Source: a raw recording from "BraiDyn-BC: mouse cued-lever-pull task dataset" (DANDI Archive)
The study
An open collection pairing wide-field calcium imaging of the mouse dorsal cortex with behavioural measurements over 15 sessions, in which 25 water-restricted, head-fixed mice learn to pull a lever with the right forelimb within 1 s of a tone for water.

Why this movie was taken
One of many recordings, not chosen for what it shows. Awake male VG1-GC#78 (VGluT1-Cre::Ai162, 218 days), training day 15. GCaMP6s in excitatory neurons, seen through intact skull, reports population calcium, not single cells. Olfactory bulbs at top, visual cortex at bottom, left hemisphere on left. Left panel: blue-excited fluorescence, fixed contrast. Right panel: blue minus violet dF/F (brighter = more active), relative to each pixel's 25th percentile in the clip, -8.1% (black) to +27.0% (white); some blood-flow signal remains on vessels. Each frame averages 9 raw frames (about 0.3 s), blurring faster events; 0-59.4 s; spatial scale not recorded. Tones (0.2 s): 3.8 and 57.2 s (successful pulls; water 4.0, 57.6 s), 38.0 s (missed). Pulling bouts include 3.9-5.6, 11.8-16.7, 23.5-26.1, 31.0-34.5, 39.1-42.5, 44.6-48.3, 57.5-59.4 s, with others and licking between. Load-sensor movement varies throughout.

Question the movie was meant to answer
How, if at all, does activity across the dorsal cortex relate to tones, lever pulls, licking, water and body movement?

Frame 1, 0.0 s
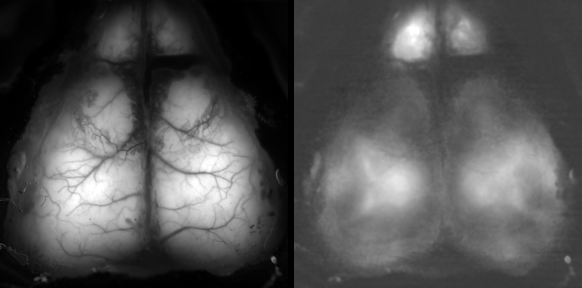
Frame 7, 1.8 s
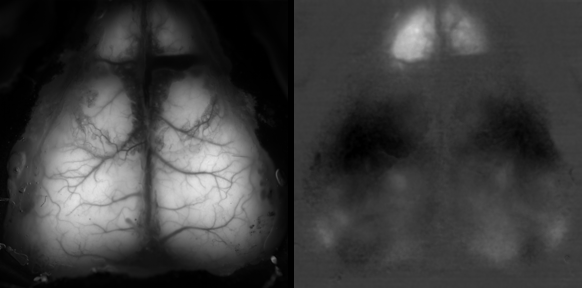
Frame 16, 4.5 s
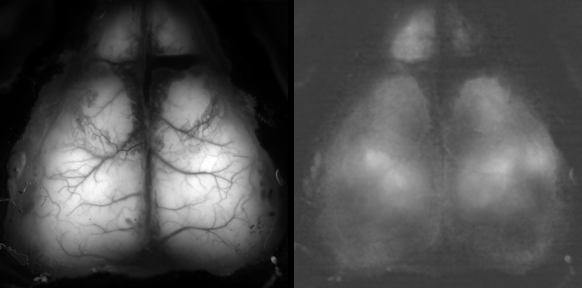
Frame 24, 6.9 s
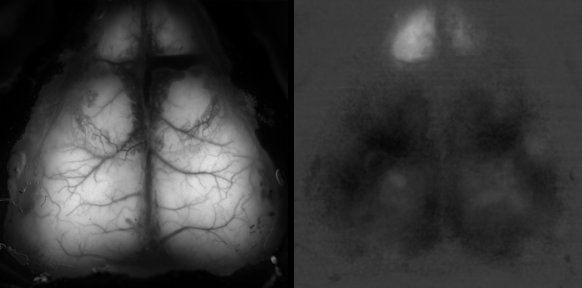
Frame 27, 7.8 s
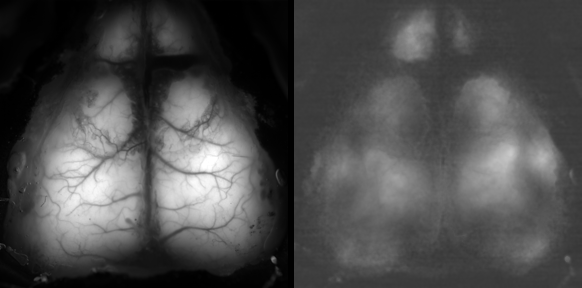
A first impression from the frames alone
Tones came only after the longest pull-free gaps, so the pre-tone 'frontal up, limb down' state may be selected by the task. In the listed behaviour, the three tones (3.8, 38.0, 57.2 s) follow the last known pull by about 3.8, 3.5 and 3.7 s. The other pull-free gaps I can reconstruct last about 3.1 s or less (16.7-19.8, 20.7-23.5, 28.6-31.0 s) and contain no tone. If a premature pull resets the tone timer, every tone requires successful withholding. The frames show low limb sensory cortex before or around each tone (3.3, 38.1, 55.8 s) and raised anterolateral frontal cortex before or around it (faint at 3.3 s, strong at 37.2 and 57.0 s). The notes read this as unspecific waiting. It could be withholding or timing activity that the task itself selects. Many uncued bouts also start about 3.5-5 s apart, as if the mouse were timing the expected tone. The reset rule is inferred and the pull list may be incomplete.

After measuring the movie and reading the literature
Tones wait for the mouse to stop pulling
In this lever task the tone comes only after the mouse has left the lever alone for 3-4 seconds, a published rule, so the brain pattern before a tone is that of a mouse that stopped pulling seconds ago; no separate sign of 'holding back' was shown, though limb cortex was lower than in similar pauses at rest in the one mouse compared.

What cannot be tested comes first: these clips have no video, load only in 2 s means, and few long pauses without a tone, so withholding cannot be separated from stillness or preparation.

In this task a mouse pulls a lever when it hears a tone. The first reader noticed that tones came only after the longest pauses in pulling, and suggested that the cortical pattern before them is selected by the task and may be activity for holding back.

The timing is right. The three tones came 3.6, 3.5 and 3.8 s after release; no toneless pause exceeded 3.1 s. In four task clips from three mice, 11 of 11 tones with a known prior release came 3.4-4.0 s after it, while 3 of 50 toneless pauses lasted 3.5 s or more. The source paper states why: the interval is 3-4 s, and a pull within it adds another 3-4 s. This is design, not a finding.

The pattern is there too. Before 3 of 3 main-clip tones frontal cortex was up 6-10%; limb sensory cortex was below baseline before two and near it before the third. The combined frontal-minus-limb index was high before tones in 4 of 4 clips, but a frontal rise was weak or absent in one.

The reading as withholding is not shown. Limb cortex is strongly active in pulling and falls after release. In the task clips the index follows time since release (rho 0.57-0.80) and stillness (rho -0.58 to -0.85). With both removed, a pre-tone excess remains in only 1 of 4 clips (+0.30 z). Pauses that earned a tone did not differ from pauses broken by a pull at 0.9-2.4 s (p 0.32-0.94), nor later in limb or index; late frontal signal leaned higher in tone pauses (p 0.06-0.33).

One comparison goes against a pure time-since-pull account. In the same mouse, at equal time since release and similar mean load, limb cortex was lower in task pauses than at rest from 2.1 s on (p 0.002-0.024), and the index was higher at 2.7-3.6 s (p 0.010); frontal cortex did not differ. It rests on one mouse, one rest clip, another day and separate display baselines, any of which could produce it. At rest the index also follows time since release only weakly (rho 0.22). Regular timing of pulls was not shown (p 0.18).

The nearest opened work on cortex is PMC9671502, where limb and motor cortex carry information seconds before self-paced pulls and recent pulls contaminate the signal. Frontal activity with effector-area suppression in withheld licking is known from PMC8285666. What is left as new is only the unreplicated limb difference. The practical inference, for the clips counted, is a caution: the pre-tone period is conditioned on seconds without pulling and is not a neutral baseline.

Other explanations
1. Task-selected withholding. For: lower limb late in task gaps than at rest, and a non-significant late frontal excess (p 0.06-0.33). Against: no tone-versus-broken difference in limb or F-L in any window; frontal no different from rest; frontal also peaks around uncued pulls (about 22, 24, 42.6 s). About 12%.
2. Task context or pulling history: the task clips have more pulling (limb in-pull 10.5 and 11.4% against 9.0% at rest), different days and different 25th-percentile baselines, which could set limb lower in task gaps. Accounts for the rest difference without withholding. About 50%, compatible with the main explanation.
3. Preparation or expectation of the next pull or tone. Not separable from withholding at 3.3 frames/s with 11 tones. About 20%, overlapping.
4. The mouse times the tone. Onset-interval CV 0.41 in task, 0.59 at rest, p 0.18; median 3.5 s at rest. Not shown. About 15%.
5. Uncued licking, whisking or face movement. Not testable: no video, and load only as 2 s means. About 25%, overlapping.
6. GCaMP6s decay and blood-flow residue. Likely shape the slow limb fall; do not explain brief frontal rises.

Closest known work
PMC12307678 (opened): same data, states the rule; no analysis of pre-tone cortex in the passages read.
PMC9671502, Mitelut 2022 (opened, passages), nearest on the cortex: widefield imaging of self-initiated lever pulls with a 3 s lockout; limb and motor cortex carry pre-pull information for seconds; mice tend to move less before pulls; recent repeated pulls likely enforce oscillations, so pulls within 15 s are excluded. Same confound and areas; no tone, no broken-versus-completed gaps. Left as new: only the unreplicated task-versus-rest limb difference in one mouse.
PMC8285666, Esmaeili 2021 (opened, passages): orofacial cortex suppressed while ALM stays active when licking is withheld, with causal tests. Same theme; another effector, cue-evoked.
PMC8186564, Orsolic 2021 (opened, passages): mice withhold licking and wheel movement; expectation modulates secondary motor responses. Different task.
PMC10601372 (opened, passages): pulls reset the holding time and extend the interval; similar rule.
PMC13738511 / PMC13746218 (opened, abstract only): cortical rotation phase at a randomly timed cue predicts pulling; dataset not named in the abstract, so no link claimed.
PMC12370711 (opened): lever task, passage not relevant.
PMC12005370 (not opened, abstract from search): rat motor cortex and striatum in waiting.

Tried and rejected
Tones independent of pulls: rejected (0 of 20,000 shifts; rule). Tone against broken gaps: no difference at 0.9-2.4 s; later windows leave only 1-7 broken gaps per clip in 2-4 clips, F-L p 0.52-1.0, limb p 0.19-0.98, frontal p 0.06-0.33 always higher in tone gaps. Only large effects are excluded; the ROIs do detect the large limb rise in pulls. My earlier statement that the resting mouse reaches an equal state holds for single moments (F-L +14 before a pull at 18.5 s) but not at matched lag, and is withdrawn as a general claim. Rhythmic timing: not shown (p 0.18). rec_16131127 as a control: no pre-tone effect (p 0.60), but its signal extends outside the brain. Processing: 0.3 s averaging blurs onsets but cannot make the timing; the per-clip 25th-percentile baseline could create level differences between clips, including task against rest; 60 s excerpts starting about 3.8 s before a tone fix the first pre-tone gap, but later tones obey the rule too.

